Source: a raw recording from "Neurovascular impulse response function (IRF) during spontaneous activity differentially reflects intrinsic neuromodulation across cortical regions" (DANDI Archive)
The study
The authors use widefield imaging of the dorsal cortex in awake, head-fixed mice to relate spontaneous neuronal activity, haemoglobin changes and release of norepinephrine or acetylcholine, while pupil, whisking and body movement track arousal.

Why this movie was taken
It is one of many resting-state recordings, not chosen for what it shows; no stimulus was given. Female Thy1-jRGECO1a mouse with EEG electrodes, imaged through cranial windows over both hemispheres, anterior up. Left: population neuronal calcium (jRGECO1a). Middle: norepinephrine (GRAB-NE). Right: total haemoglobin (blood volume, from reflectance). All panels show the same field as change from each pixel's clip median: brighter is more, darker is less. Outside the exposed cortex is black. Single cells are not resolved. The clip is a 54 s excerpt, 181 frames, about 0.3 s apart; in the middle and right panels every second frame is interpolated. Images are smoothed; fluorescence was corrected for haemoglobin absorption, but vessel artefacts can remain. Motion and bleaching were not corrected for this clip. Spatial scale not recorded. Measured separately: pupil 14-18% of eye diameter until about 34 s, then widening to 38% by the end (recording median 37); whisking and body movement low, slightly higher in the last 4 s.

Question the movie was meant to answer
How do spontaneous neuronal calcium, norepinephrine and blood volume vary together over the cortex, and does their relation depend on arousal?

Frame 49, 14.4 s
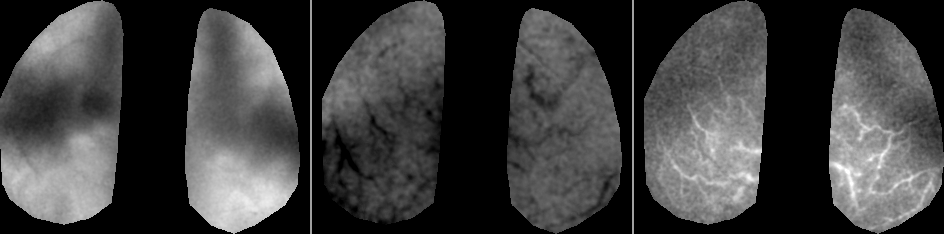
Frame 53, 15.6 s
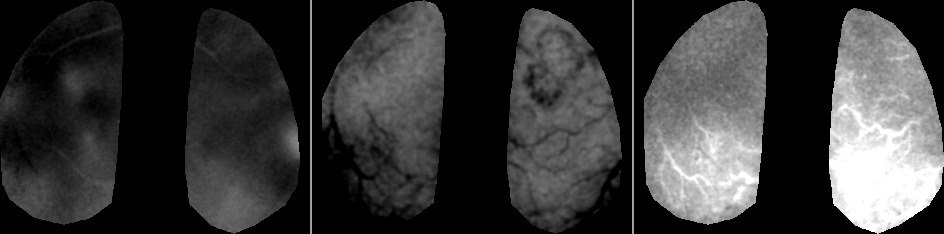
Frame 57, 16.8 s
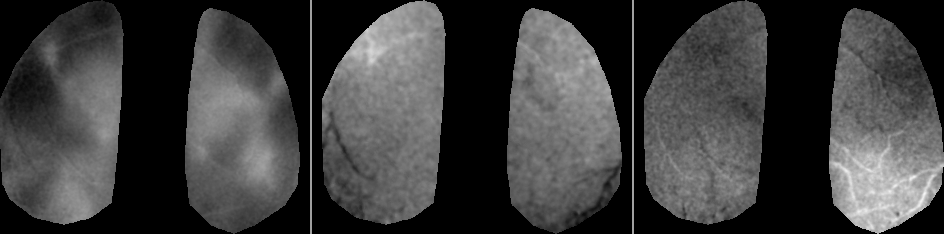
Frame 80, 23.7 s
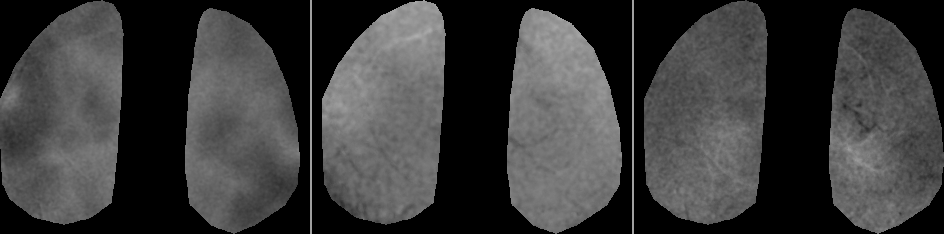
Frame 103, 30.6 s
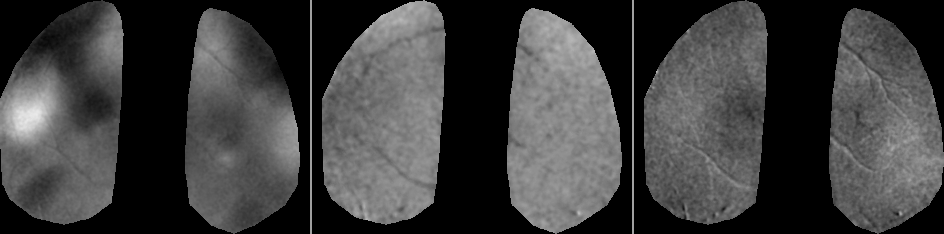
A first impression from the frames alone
A left medial island whose blood volume runs against, or escapes, the cortex-wide swing. Seen: the patch is a distinct blood-poor spot at 16.8, 19.8, 26.1 and 30.6 s, but is lighter than its surroundings at 6.0-7.5, 42.3, 49.2 and 52.2 s, when most cortex is blood-poor. Its neurons are conspicuously silent at 10.8, 18.3, 26.1 and 30.6 s and relatively active at 6.0 and 41.4 s. Inference: this territory may have its own activity-driven blood rhythm, opposed to the norepinephrine-linked global one, or weak adrenergic constriction. Summaries averaged over the cortex would hide it.

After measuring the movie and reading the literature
Blood in a midline patch follows local neurons
In one recording, a small patch of cortex beside the midline differed in blood volume from its surroundings mostly in step with its own nerve-cell activity about one second earlier; its apparent opposition to the rest of the cortex came from a single slow change in arousal.

The patch is real, but its supposed rebellion is weak. Over the clip its blood volume follows the cortex (r = 0.65, slope 0.62, against 0.92 and 0.91 for the surrounding ring). Only its difference from the ring is opposed to the hemisphere (r = -0.54), and this comes from one slow change: p = 0.12 against phase-randomised traces, and -0.10 once drift is removed. Many patches look opposed in this way (94 of 555). The reader's frames are nevertheless right, with the stated sign at 9 of 9 blood and 6 of 6 calcium comparisons measured, and the patch differs from its ring in blood volume more than any other of 555 patches.

What drives the difference? The best-supported answer is the neurons of the patch. Seed maps of calcium and blood outline the same module, with a partner on the right. Relative calcium, delayed and smoothed by a 1 s kernel, predicts relative blood volume with r = 0.88, or 0.89 without drift, and predicts held-out halves (R2 0.67 and 0.75). Calcium from elsewhere does not (median r = -0.03, 337 patches). At the two positions in five movies, this coupling is significant in 8 of 10 cases; it fails in two positions of the other mouse.

Local calcium also absorbs the opposition in this patch (-0.54 to -0.10). That does not generalise: it does so in 3 of 94 opposed patches here and in none of 261 in four other movies. Elsewhere another cause, perhaps regional differences in vascular amplitude, must apply; this was not tested.

Weak adrenergic constriction is not needed, since with calcium included the norepinephrine coefficients of patch and ring are alike (-0.37 and -0.40). The local norepinephrine panel still explains part of the difference (partial r = -0.60). Its strongest match is at zero lag, so it may be release or residual haemoglobin signal; the data cannot decide.

Patch calcium rose with norepinephrine here (r = 0.65, uncorrected p = 0.013), less without drift (0.35), and not in the mouse's other clip (-0.05), where the patch follows the global swing.

Processing could contribute: subtracting each pixel's median from a 54 s excerpt sets the zero, so 'rich' and 'poor' are relative, and the excerpt spans one pupil widening. Smoothing and interpolation do not create a calcium lead of about 1 s in one place, but smear its timing. Widefield signals mix depths.

Local plus global haemodynamic components are published, and the dataset abstract states that calcium plus norepinephrine predicts haemodynamics. What remains is one instance.

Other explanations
1. Local norepinephrine (less where the patch is blood-rich) or residual haemoglobin in the GRAB channel. About 15%, as main cause or equal partner. For: GRAB difference and THb difference correlate -0.77 at zero lag, decaying with lag, and -0.60 with calcium held constant. Against: smaller beta than calcium; almost none in other5 (partial -0.08). The zero-lag peak suggests optics, but the mutant control peaks at 1.8 s (-0.52), so neither optics nor release is shown.
2. Weak adrenergic constriction in the patch. About 7%. For: simple THb-NE slope half the ring's (-0.18 against -0.36). Against: with local calcium in the model, -0.37 and -0.40; partial r -0.75 against cortex mean -0.80. Depends on the same uncertain GRAB signal.
3. Intrinsic blood rhythm independent of neurons. About 4%. Against: held-out calcium prediction above.
4. Window, dura or vessel artefact. About 2%. For: single wavelengths unavailable. Against: calcium module with a mirror partner; calcium leads by about 1 s.
5. Haemoglobin leaking into calcium. About 2%. Against: fast correlation 0.14 at zero lag, 0.61 at 0.9-1.2 s. Lag cannot judge the slow part.

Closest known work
- Nearest paper opened: PMC4922613 (passages). Same: awake mouse cortical haemodynamics split into a local and a global component, the global one correlated with pupil. Differs: visual cortex, stimulus-driven, local neural signal presumed rather than imaged. Left as new: only this one patch and clip, with calcium imaged alongside.
- Dataset abstract (record, opened). Same: calcium plus NE model, regional differences. Differs: no mention of this patch.
- PMC11792086 (opened, passages). Same: resting calcium and haemodynamics; retrosplenial coupling differs. Differs: no NE, no local/global separation.
- PMC10592480 (opened, passages). Same: awake widefield, correlations vary with arousal; cites earlier work that resting haemodynamics are largely predicted by excitatory activity. Differs: no NE sensor.
- PMC11177117 (opened, passages). Similar method with an acetylcholine sensor; not this result.
- PMC5206542 (not in the open collection): title only, cited in a check.
- PMC7758068 (abstract only): arousal state and neurovascular coupling.

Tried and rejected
- True opposition to the global swing: rejected, raw r = +0.65; opposition of the difference is one slow event, p = 0.12.
- My draft's suggestion that local calcium generally explains such opposition: rejected, 3 of 94 opposed patches here and 0 of 261 elsewhere.
- My draft's statement that the other mouse shows no such island: narrowed, other3 has a weaker slow one.
- A fixed property of the place: not supported, absent in the same mouse's other clip.
- Weak adrenergic constriction: not needed once calcium is included.
- Clipping: absent.
- Not possible here: single-wavelength test, atlas registration, more transitions, causal manipulation.

